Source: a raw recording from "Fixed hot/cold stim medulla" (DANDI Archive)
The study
The authors image live larval zebrafish by two-photon microscopy while the water flowing past them is warmed and cooled, to ask how neurons of the medulla represent hot and cold.

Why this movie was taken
It is one of many recordings; hindbrain planes were recorded one after another, each during its own run of the same temperature sequence. This is plane index 4 of fish 85 (6 days post fertilisation, nac -/-; Elavl3-H2B:GCaMP6s). It was not chosen for its content and may be uneventful. The indicator sits in neuronal nuclei; each small spot is a nucleus, brighter when its neuron is active. There is one grey panel, 171 frames, each a 6.3 s average of 15 raw frames, covering 0-1068 s; pixels are 0.893 µm. Approximate temperatures: 24.7 °C until 27 s; 18.6 at 78 s; 25.3 at 105 s; 24.1 at 136 s; 30.9 at 162 s; 28.7 at 195 s; 34 at 216-225 s; about 32.3 at 253-320 s; 18.4 at 413 s, held to 498 s; about 25 at 543-627 s; about 32 at 656-742 s; 25.5 at 807 s; about 18 at 920-971 s; 29.1 at 1009 s; 25.3 at 1051 s; 29.1 at the end. Averaging hides fast events. Contrast is fixed; motion and bleaching are uncorrected, focus may drift, speckle is photon noise, and the view may be rotated or mirrored. The field may include regions beyond the medulla.

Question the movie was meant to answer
Does nuclear fluorescence change with water temperature in this plane, and if so, where, when and in which direction?

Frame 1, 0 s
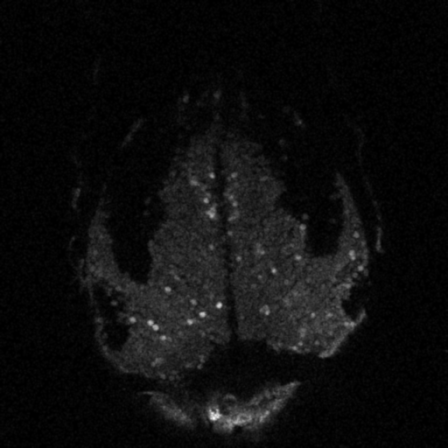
The system is the brain of a living 6-day zebrafish larva, cut optically through two lobes packed with neurons on either side of a dark midline cleft. The narrowing end is probably the caudal hindbrain, but the orientation is not given and the broader parts may lie outside the medulla. The dark spaces beside the lobes lack labelled nuclei; they could be neuropil, ventricle or non-neural tissue.

When a neuron fires, calcium enters and reaches its nucleus, where GCaMP6s brightens. The nuclear signal rises and decays over seconds, so it reports sustained activity better than single spikes. In zebrafish, trigeminal and other somatosensory neurons sense skin temperature and pass it to hindbrain circuits, which also help shape swimming. Cooling and warming should show whether neurons here follow heat, cold or temperature change, or ignore them.

The larva is now at its starting temperature of about 24.7 °C. Most nuclei form a dim, even carpet, with sparse bright ones flanking the midline in the narrower part and scattered through both broad lobes. These neurons may be spontaneously active, or may simply hold more indicator; one frame cannot separate the two, so this is the baseline, not a thermal response.

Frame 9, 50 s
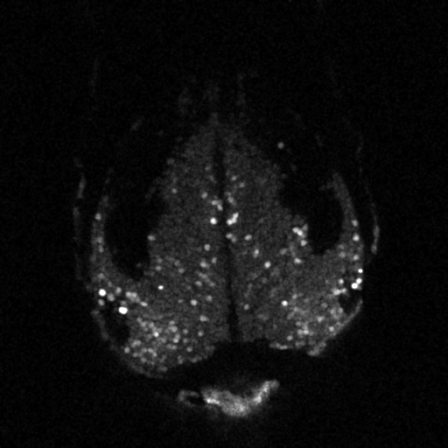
As the water starts to cool, neurons in the outer parts of both broad lobes become active together. Nuclei bordering the lateral dark pockets and clusters at the blunt ends of the lobes are only slightly brighter by 31 s, then much brighter by 44-50 s. Neither side is consistently ahead: one cluster is slightly brighter at 38-44 s and the other by 50 s. This build-up through the cooling ramp suggests sustained, bilateral cold-related drive, perhaps from skin thermosensory pathways, or release from warmth-driven inhibition. A direct effect of cold on GCaMP6s should brighten all nuclei, yet most of the carpet stays dim. Arousal or attempted swimming could also recruit these cells, and one ramp cannot separate absolute cold from falling temperature.

Not every new bright nucleus is a response. The tissue outline and the set of visible nuclei shifted by 19 s, before cooling, so the row lit at the start probably left the focal plane. Several bright midline neurons were also already bright before the ramp.

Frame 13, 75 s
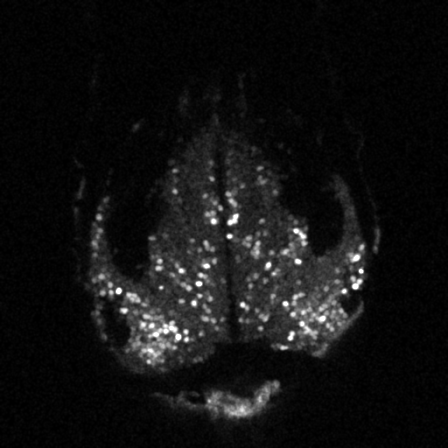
Cooling is now recruiting a much larger population as the water nears 18.6 °C. In one lobe, a tight group of neurons on the medial side of the blunt-end cluster switches on by 57 s. The rest of that cluster brightens by 63-69 s, and the opposite lobe nearly catches up by 75 s. Scattered neurons closer to the midline, and a few on both sides of the narrower part, join while the carpet between them stays dim.

This steady, bilateral build-up suggests cold drive spreading through hindbrain circuits, or cells with different thresholds. H2B-GCaMP6s signals decay over about 4 s [PMC8154985], perhaps more slowly in the cold, so a rise lasting some 30 s mostly reflects growing activity. The spread is not perfectly smooth: at 63 s nuclei light across both lobes at once and even the carpet brightens by about 7%, while the tissue outline stays in place. Brief arousal or attempted swimming could add to the cold drive there, though behaviour was not recorded.

A few lateral nuclei that were among the brightest at 50 s have lost most of their signal, perhaps through adaptation or a small change in depth. Rewarming should help separate cold from cooling rate.

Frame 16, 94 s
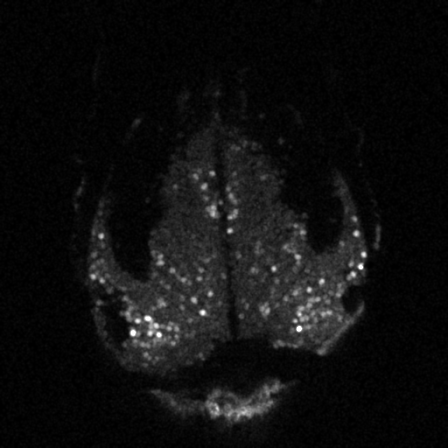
Rewarming is withdrawing the cold-associated drive, although many recruited neurons are still partly active at 94 s. One blunt-end cluster fades first, starting at 82 s and falling to less than half its peak by 88 s; its counterpart holds to 82 s and is near or below half by 88-94 s. Scattered medial neurons of both lobes also dim. The clusters halve when the water has returned to only about 21-22.5 °C, close to where they switched on during cooling, which fits drive that depends on how cold the water is. Sensitivity to falling temperature or adaptation could also contribute, since one cluster begins to fade while the water is still below 20 °C, and heating could actively inhibit them.

At 94 s several different nuclei shine in the lateral part of the first cluster, with others along the outer margins. These may be warming-activated neurons, but the neighbouring dark pocket changed shape in this interval, so some may simply have entered focus. Several midline neurons stay visible but dimmer.

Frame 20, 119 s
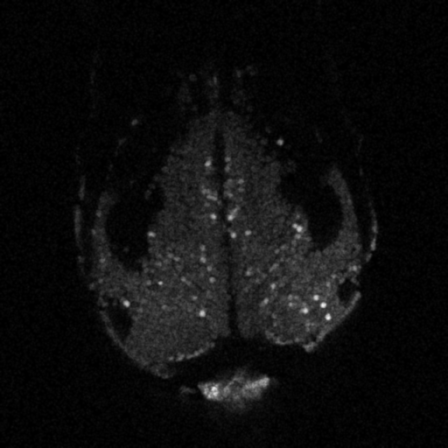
As the water finishes rewarming and levels off near 25 °C, the cold-driven clusters fall silent while a different set of neurons at the outer margins briefly fires. Both blunt-end clusters lose more than half of their remaining signal between 94 and 101 s and are close to baseline by 107-113 s. Nuclei beside the dark lateral pockets do the opposite: they are dim in the coldest water, bright at 101-107 s and dim again by 119 s. Because they were dim at the cold peak, lingering cold-evoked calcium cannot easily explain them, and drive from rising temperature is more likely. Scattered medial neurons also stay bright to about 107 s, then mostly dim.

Focus is a serious alternative, because the tissue slides by several micrometres between 94 and 119 s and the lateral pockets keep changing shape, so the clusters may partly be leaving the plane and the marginal nuclei entering it. One bright neuron near the midline nonetheless persists while its neighbours fade, suggesting some real local decline. By 119 s a few lateral neurons brighten in the second lobe's cluster; spontaneous activity or newly focused cells could explain them.

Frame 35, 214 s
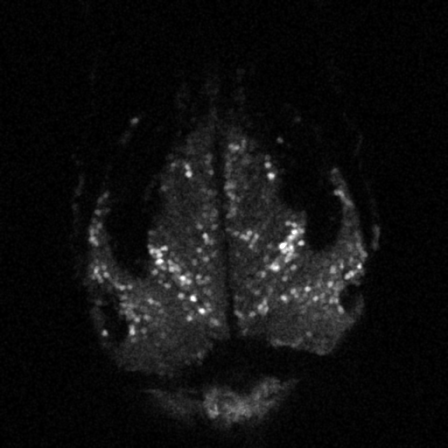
Heating now recruits a different, strikingly bilateral population: an oblique band of neurons in each lobe, running from the inner edge of the dark lateral pocket toward the midline. Both bands are faint near 24 °C, begin to brighten by 151 s and become intense abruptly at 157-163 s, at about 30-31 °C. They dim through 182-201 s as the water slips toward 28.7 °C, then surge again on the climb to 34 °C. Outer-margin neurons join both rises.

The first surge is also unusually broad. At 157 s groups in the narrower part light together with the bands and the whole carpet brightens by roughly a tenth, then the narrower part falls back within about 6 s while the bands stay bright. Paired groups there light again at 207-214 s. A brief arousal or attempted swimming riding on the warm drive would explain such short, widespread recruitment, but behaviour was not recorded.

The tissue shifts during both heating steps, so focus probably contributes. Yet by 182 s the outline again resembles 119 s and the bands remain brighter, supporting real activation. The blunt-end clusters recruited by cooling stay mostly dim, arguing against general arousal alone. Warmth level, and warming rate with adaptation, both remain possible.

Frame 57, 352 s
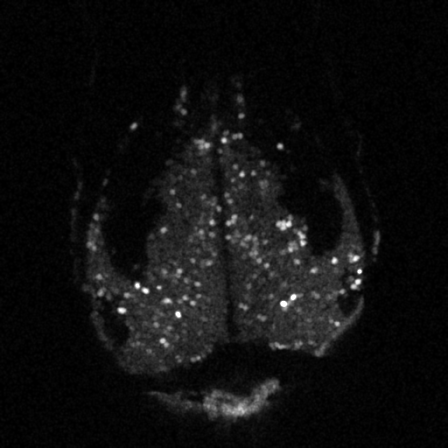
A long stretch of steady warmth keeps the oblique bands active, which points to neurons following warmth level more than warming rate. Both bands stay bright from 239 to 308 s with the water near 32 °C for most of that time, and show no overall decline, so adaptation is limited. A group near the midline of one lobe joins them.

A short, widespread burst is superimposed on this. At 258 s the carpet brightens by about 17% and groups in the narrower part, quiet by 239 s, flash on and are dim again at 264 s. Temperature is steady and the outline does not move, so neither a thermal step nor a sideways shift explains it; spontaneous arousal or attempted swimming is a reasonable guess. Some narrower-part neurons flash again at 283 s.

Cooling then withdraws the warm drive: the bands thin at 327 s and are much dimmer by 352 s, at roughly 27-28 °C. A remnant beside one lateral pocket and a bright pair in the same lobe persist. Meanwhile neurons light on both sides of the narrow tip, probably driven by falling temperature or released from inhibition, although some may have entered focus.

The blunt-end clusters remain mostly dim, though cooling is about as fast as in the first ramp. Cooling rate alone therefore does not explain them; they also need colder water.

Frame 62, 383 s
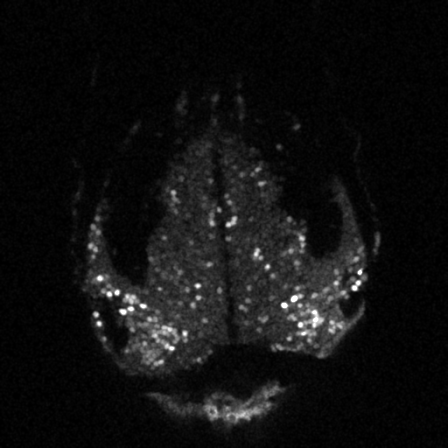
Continued cooling now re-recruits the blunt-end clusters that answered the first cold ramp, this time almost simultaneously in both lobes. Scattered nuclei brighten faintly by 358-364 s, the clusters fill in by 371 s, and they intensify through 383 s, when the water is probably near 23 °C. The outline is nearly stable until 377 s, so focus cannot easily explain this repeat. Outer-margin neurons also brighten, so that region probably mixes cold- and warm-responsive cells.

The delay supports a need for both cool water and falling temperature: the clusters were quiet during early cooling from 32 °C, and also at a steady 24.7 °C at the start, yet activate now as the water falls through roughly that level.

The last of the warm-driven bands and the group near the midline fade as cold drive grows, perhaps through opposing inhibition. The narrow-tip neurons dim from about 364 s although cooling continues, weakening my simple falling-temperature explanation; adaptation or mid-range tuning is possible, with a focal shift probably completing their loss at 383 s.

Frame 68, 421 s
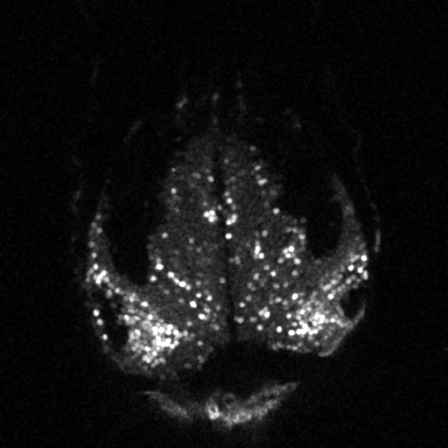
Deepening cold is spreading activity beyond the blunt-end clusters into the middle of both lobes, probably by bringing in higher-threshold neurons. In one lobe, an oblique row of nuclei running from the inner edge of the lateral pocket toward the midline is faint at 390-396 s and bright by 408-421 s. The opposite lobe answers with more scattered cells and a group beside its pocket, while neurons flanking the midline in the narrower part also strengthen. The outline stays nearly stable and the carpet around them dim, favouring selective recruitment over a focal shift or a general effect of cold on the indicator.

The row lies within warm-band territory, so opposing inhibition cannot silence that whole region. Warm- and cold-responsive cells may intermingle there, or some may respond at both extremes.

The clusters still intensify at 421 s, although cooling ended near 413 s. Sustained cold drive or slow nuclear calcium could explain this; the coming hold should help separate them.

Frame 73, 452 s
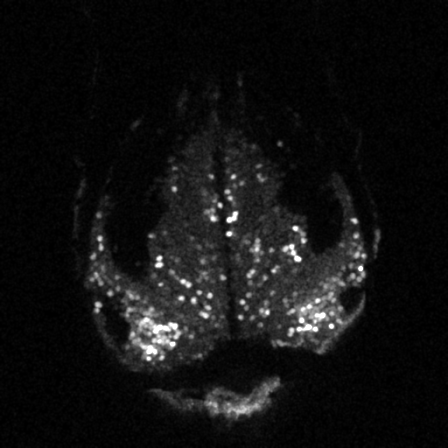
Holding the water near 18.4 °C keeps much of the cold-recruited population active, so these neurons do not need continued cooling to stay on. Both blunt-end clusters peak at about 427-434 s, after the ramp has ended, and still hold many bright nuclei at 452 s, nearly 40 s into the hold. In the first cycle they fell by half within 10-13 s of the start of rewarming and were near baseline within about 30 s, and H2B-GCaMP6s itself decays over about 4 s [PMC8154985], so lingering indicator signal is unlikely to explain this persistence. That earlier collapse looks like loss of cold drive or inhibition by warming, and my 383 s requirement for falling temperature was too strict.

The response is nevertheless relaxing: by 446-452 s both clusters have lost roughly a fifth to a quarter of their peak signal, and the oblique row and scattered medial neurons weaken, probably through partial adaptation. A group beside one lateral pocket stays bright or strengthens, and midline neurons persist, so the decline is not uniform. Tissue beyond the lobes changes shape from 440 s, so slow focal drift may account for some losses, especially among the outer-margin neurons.

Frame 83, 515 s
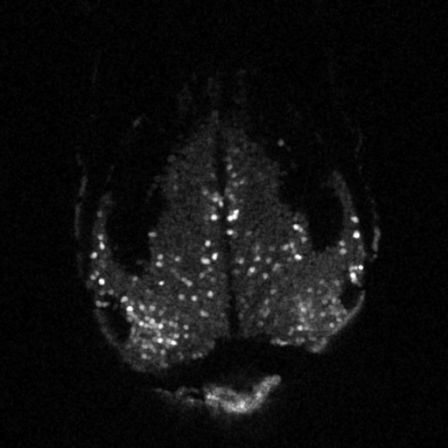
Cold drive fades slowly while the water stays near 18.4 °C, then falls away faster once rewarming begins. Both blunt-end clusters thin gradually from 465 to 496 s but keep many active nuclei, so these neurons carry a sustained cold signal with partial adaptation. A few medial neurons in one lobe strengthen at 465-471 s before dimming, so the decline is not uniform.

By 515 s, after some 17 s of rewarming to perhaps 21 °C, that lobe's cluster has largely dimmed. The opposite cluster is weaker but still active, and its brightest nuclei now lie partly along its lateral side. Loss of cold drive or inhibition by warming fits this acceleration, as in the first cycle.

Some outer-margin nuclei brighten as the clusters fade, as does a small group beside the midline that was already visible by 484 s; rising temperature may be driving them. A slight focal change at 515 s could contribute, but the midline neurons that stay bright argue against a general loss of signal.

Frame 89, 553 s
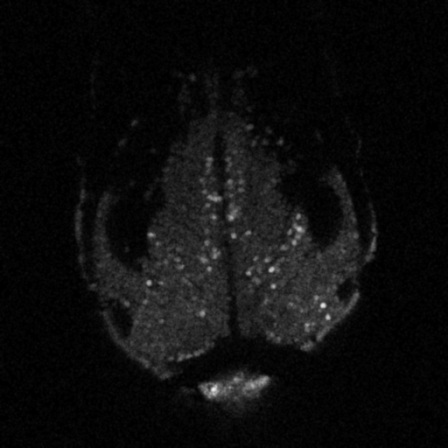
Rewarming finishes switching off the cold-driven clusters, with water temperature probably passing 22-23 °C. The cluster that had held on longer still has bright nuclei at 521 s but has largely lost them by 528 s, while the tissue outline barely changes, so lost cold drive or inhibition by warming explains this better than focus.

Outer-margin neurons and scattered neurons in the middle of that lobe outlast the cluster, staying bright to 534 s and fading from 540 s as the ramp ends. The first rewarming ran in the same order, supporting a response to rising temperature at the margins, although slowly clearing nuclear calcium could also contribute.

In the opposite lobe, a small group near the midline peaks around 540 s, and some neurons beside the lateral pocket remain active at 553 s; a few lateral nuclei in its cluster light from 547 s. However, the tissue beyond the lobes changes shape from 540 s and new nuclei appear beside the narrow tip, so focal drift probably exaggerates the late losses and gains.

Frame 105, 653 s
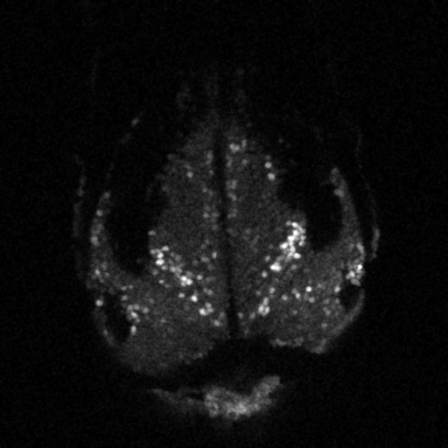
A striking burst interrupts the plateau near 25 °C: at 565 s both oblique band territories, the outer margins and parts of the narrower region light together, and the whole carpet brightens by about 20%. Six seconds earlier the lobes were quiet, and by 572 s most of the signal has gone, leaving scattered neurons in both lobes and one blunt-end cluster that fade by 584 s. Neither the temperature nor the tissue outline changes as the burst begins, so this is neural activity that needs no warming. Its spread resembles the broad surge at 157 s more than the steadier pattern of the warm hold, and arousal or attempted swimming is the likeliest explanation, although behaviour was not recorded.

Renewed heating then re-engages the warm-driven population. Both bands are patchy at 622 s and weak at 635 s, flare at 641 s near 28 °C, dip at 647 s in one lobe especially, and are intense again by 653 s, near 31 °C. Outer-margin neurons beside the small lateral pockets join in both lobes, while the blunt-end clusters stay mostly dim. This repeats the first warm cycle, making a reproducible, bilateral heat response more likely than chance activity.

Small groups in the narrower part light at 641 and 653 s, while midline neurons dim, perhaps through inhibition.

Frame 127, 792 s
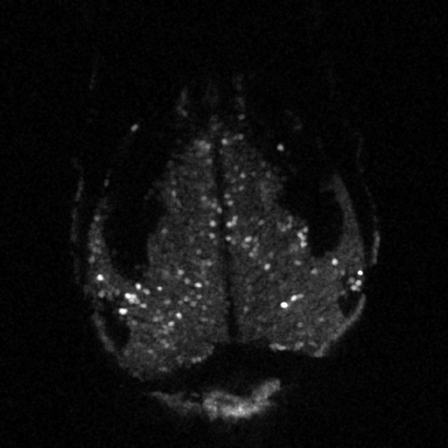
Cooling from about 32 °C withdraws the warm drive again, but this time part of the population has already weakened during the hot hold. Both oblique bands thin from 678 to 722 s at nearly constant warmth, although a core of band neurons stays about as active as before, so adaptation is partial and uneven; a small tissue shift at 679 s may exaggerate it. The group near the midline of one lobe is meanwhile recruited from about 672 s.

The bands then rebrighten abruptly at 735 s, while the water is still near 32 °C and before cooling begins, together with groups in the narrower part and a carpet about 12% brighter. The surge strengthens at 748 s with the midline-side group. No temperature change precedes it and the outline hardly moves, so it looks like the burst at 565 s riding on warm drive; arousal or attempted swimming is a guess.

The bands dim by 766 s and are mostly gone by 792 s, near 27 °C, leaving a remnant beside one lateral pocket, as in the first warm cycle. Neurons flanking the narrow tip light again at 766-792 s, making a real response to cooling, or to mid-range temperature, more plausible. A few lateral neurons and a pair in the opposite lobe, bright by 748 s, outlast the bands, so they probably follow different inputs. The blunt-end clusters stay mostly dim, consistent with their need for colder water.

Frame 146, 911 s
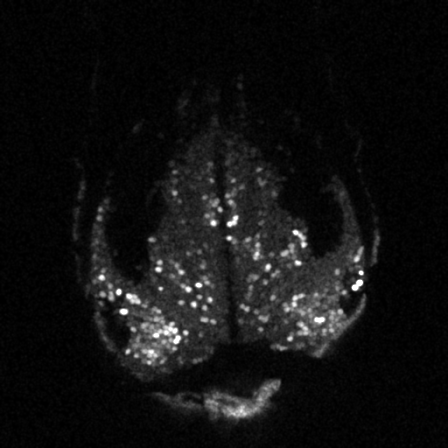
A third round of cooling recruits the blunt-end clusters again, making their cold response reproducible in both lobes. They are nearly silent at 829 s, brighten weakly at 854 s, slacken at 873 s, then build from 892 s to intense activity at 911 s, with the water approaching 18 °C. The outline stays nearly stable from 829 s, so focus is an unlikely cause.

This rise is slower than in the second cycle, when the clusters were already strongly active at perhaps 23 °C. Cooling is probably gentler now, so the delay suggests that cooling rate adds to cold level, although adaptation from earlier cycles or uneven cooling could contribute.

Oblique rows and scattered medial neurons also strengthen through 911 s, now clearly in both lobes, as do neurons flanking the midline in the narrower part, repeating the late spread seen at 421 s. Narrow-tip neurons had gone by 810 s, consistent with mid-range tuning, but surrounding nuclei also vanished, so focus probably contributed.

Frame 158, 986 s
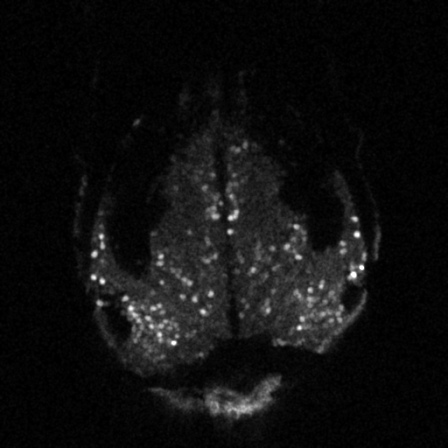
Sustained cold keeps both blunt-end clusters strongly driven until rewarming abruptly withdraws that drive. The weaker cluster nearly catches up by 936 s as more of its neurons join, and both remain intense at 961 s, some 40 s after the water reached about 18 °C. Partial adaptation recurs: by 968 s both are about a fifth below their peaks, much as in the second cold hold. Oblique rows and scattered medial neurons also strengthen to about 924-936 s, probably through slow recruitment, before easing.

The clusters soften further by 974 s, then both drop sharply with the medial neurons by 986 s, when the water is only near 21-22 °C, about the same temperature at which they halved in the earlier rewarmings. At the same time, outer-margin neurons beside the lateral pockets light in both lobes, well below the temperatures that engage the warm bands. This third repeat supports a response to rising temperature there. The outline moves very little by 986 s, so focus is unlikely to explain either change, and midline neurons remain visible, only dimmer.

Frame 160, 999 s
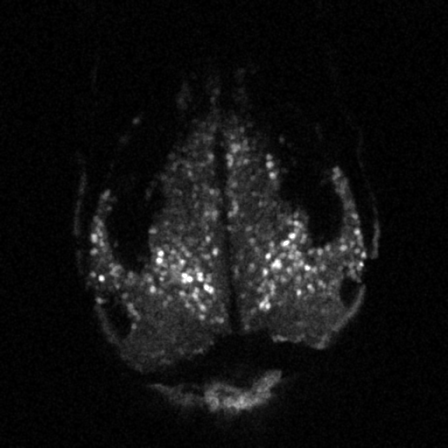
Fast rewarming ends the cold-driven state of these lobes and, within about 12 s, sets off a broad burst that includes the warm bands. Both blunt-end clusters collapse first, largely by 993 s and almost completely by 999 s. The tissue slides by about 2 µm from 986 to 993 s but keeps its outline, so lost cold drive or inhibition by warming explains this better than focus. Outer-margin neurons beside the lateral pockets are at their brightest at 993 s, continuing their response to rising temperature.

At 999 s, near 26 °C, both oblique bands turn from sparse to intense, activity spreads through the outer margins and much of the narrower part, and the carpet brightens by about 30%, while the brightest midline neurons dim. On the two earlier heating ramps the bands were still faint at 26-27 °C, and this broad pattern resembles the burst at 565 s, when temperature was constant, more than the sustained warm pattern. Arousal or attempted swimming triggered by the ramp is therefore likely, with specific warm drive beneath it. Two other larvae and another plane of this fish also brighten broadly at this point in the ramp, which suggests that the rewarming provokes the burst. The tissue shifts between 993 and 999 s, so focus may alter individual cells.

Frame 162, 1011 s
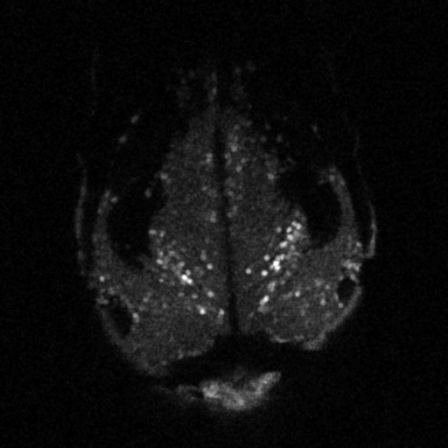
The broad burst subsides to its oblique core although the water is still heating, reaching about 29 °C near 1009 s. Both bands stay active, but many neighbouring neurons fade by 1005 s, as does most of the activity in the outer margins and narrower part, and the carpet returns to its usual level. By 1011 s the bands are thinner rows, stronger in one lobe, and the blunt-end clusters remain mostly dim.

Band neurons therefore probably receive warm drive that outlasts the burst, while the wider recruitment was a brief onset response, arousal or attempted swimming. A loss within about 6 s is compatible with H2B-GCaMP6s, whose signal decays over about 4 s [PMC8154985], and the burst at 565 s ended just as fast. The tissue hardly moves between 999 and 1005 s, so focus is not needed to explain the fade.

Neurons beside both small lateral pockets outlast much of this fading at 1005 s, then weaken. One intensely active neuron in the middle of a lobe has also dimmed by 1011 s, but a small focal change, which reshapes the lateral pockets, clouds these late losses.

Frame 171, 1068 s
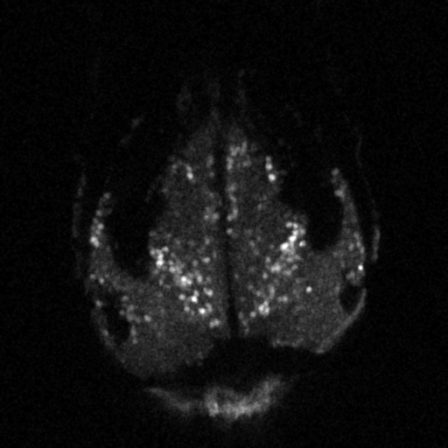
Reversing the water temperature again quiets the warm-driven population, and renewed heating brings it back abruptly. As the water cools from about 29 to 25.3 °C, the oblique bands are already weaker by 1018 s, thin further through 1043-1049 s, and one is nearly gone by 1055 s, leaving a remnant beside the opposite lateral pocket. The tissue also moves substantially at 1018-1024 and 1049-1055 s, so focus adds to these losses.

When heating resumes, the bands stay faint at 1062 s, near 28 °C, then both become intense at 1068 s, near 29 °C. Outer-margin neurons and paired groups in the narrower part join in the same step, and the carpet brightens by about 16%. Such an abrupt, widespread onset resembles the surges at 157 and 999 s, so a brief arousal or attempted swimming probably adds to the warm drive; the recording ends too soon to show what is sustained. The bands are brighter than at 1011 s, mainly in one lobe, but the water was rising at both times, so warming rate alone does not explain the difference.

One blunt-end cluster lights modestly at 1030-1049 s and fades as heating resumes. Falling temperature may drive it weakly, but its one-sidedness keeps spontaneous activity or focus possible. Across the recording, distinct populations respond repeatedly to cold and to warmth.

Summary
Neurons in this larval brain form at least two anatomically distinct, bilateral thermal populations, and each brightens as sustained firing raises nuclear calcium. Cold probably reaches them through skin thermosensory pathways. It recruited the blunt-end clusters and scattered medial neurons three times (about 44-100, 364-521 and 892-986 s). Drive outlasted cooling during the long cold holds, with partial adaptation, and fell by half each time rewarming reached roughly 20-22.5 °C.

Warmth recruited oblique bands beside the lateral pockets, mainly at 157-327, 641-766 and 999-1011 s and again at 1068 s. The bands persisted through warm holds, with uneven adaptation, and faded on cooling. A third group, beside the lateral pockets at the outer margins, fired on each rewarming from cold (about 101-107, 515-534 and 986-993 s) and was much weaker on cooling through the same temperatures, suggesting sensitivity to rising temperature.

Short, widespread bursts were laid over these responses, with the bands, narrower-part groups and carpet brightening together for about one 6 s step. Some came on heating ramps (157, 641, 999, 1068 s), others at steady temperature (258, 565, 735 s). Several midline neurons were active at baseline and in cold, and dimmer in warmth. Circuit connections, inhibition and behaviour were not observed, so my accounts of opposing inhibition, arousal and attempted swimming remain guesses.

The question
Yes: nuclear fluorescence changes with temperature, in both directions. Blunt-end clusters brighten in cold (452, 911 s) and are dim in warmth (214, 1068 s), whereas the oblique bands do the reverse as populations, although some bright nuclei within their territory also appear in cold. Most of the carpet changes little. Not every change is thermal: at 565 s the band territories lit intensely at a constant 25 °C.

The movie answers clearly at population level, but only partly for single cells. The tissue moves by several micrometres over the recording, so nuclei can enter and leave the plane. Cluster changes at 358-377, 521-528 and 829-911 s, and the bursts at 258 and 565 s, came with little movement and argue against focus as the sole cause. Level, rate, thermal history and behavioural state remain entangled.

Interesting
1. A brief brain state may add to warm drive. The broad bursts on heating ramps share a pattern with the one at constant 25 °C (565 s), and outside them the bands were not consistently stronger on warming than on cooling at 26-28 °C. The intense bands near 26 °C at 999 s therefore need not show coding of warming rate. Confidence is moderate. Test by recording tail movement, and by repeating ramps in paralysed larvae.

2. Some neurons may answer both extremes. Several nuclei in one oblique row lie at nearly the same places in warmth (214, 1068 s) and cold (452 s), perhaps signalling departure from a preferred temperature, or swimming. Confidence is low, because drift could align different cells. Test with volumetric imaging, motion correction and a stable nuclear reference label.

3. Narrow-tip neurons lit during both coolings from about 32 °C (314-364, 760-792 s). They could detect relief from heat or prefer middling temperatures. Confidence is low to moderate because of focus. Test by holding intermediate temperatures approached from either side.

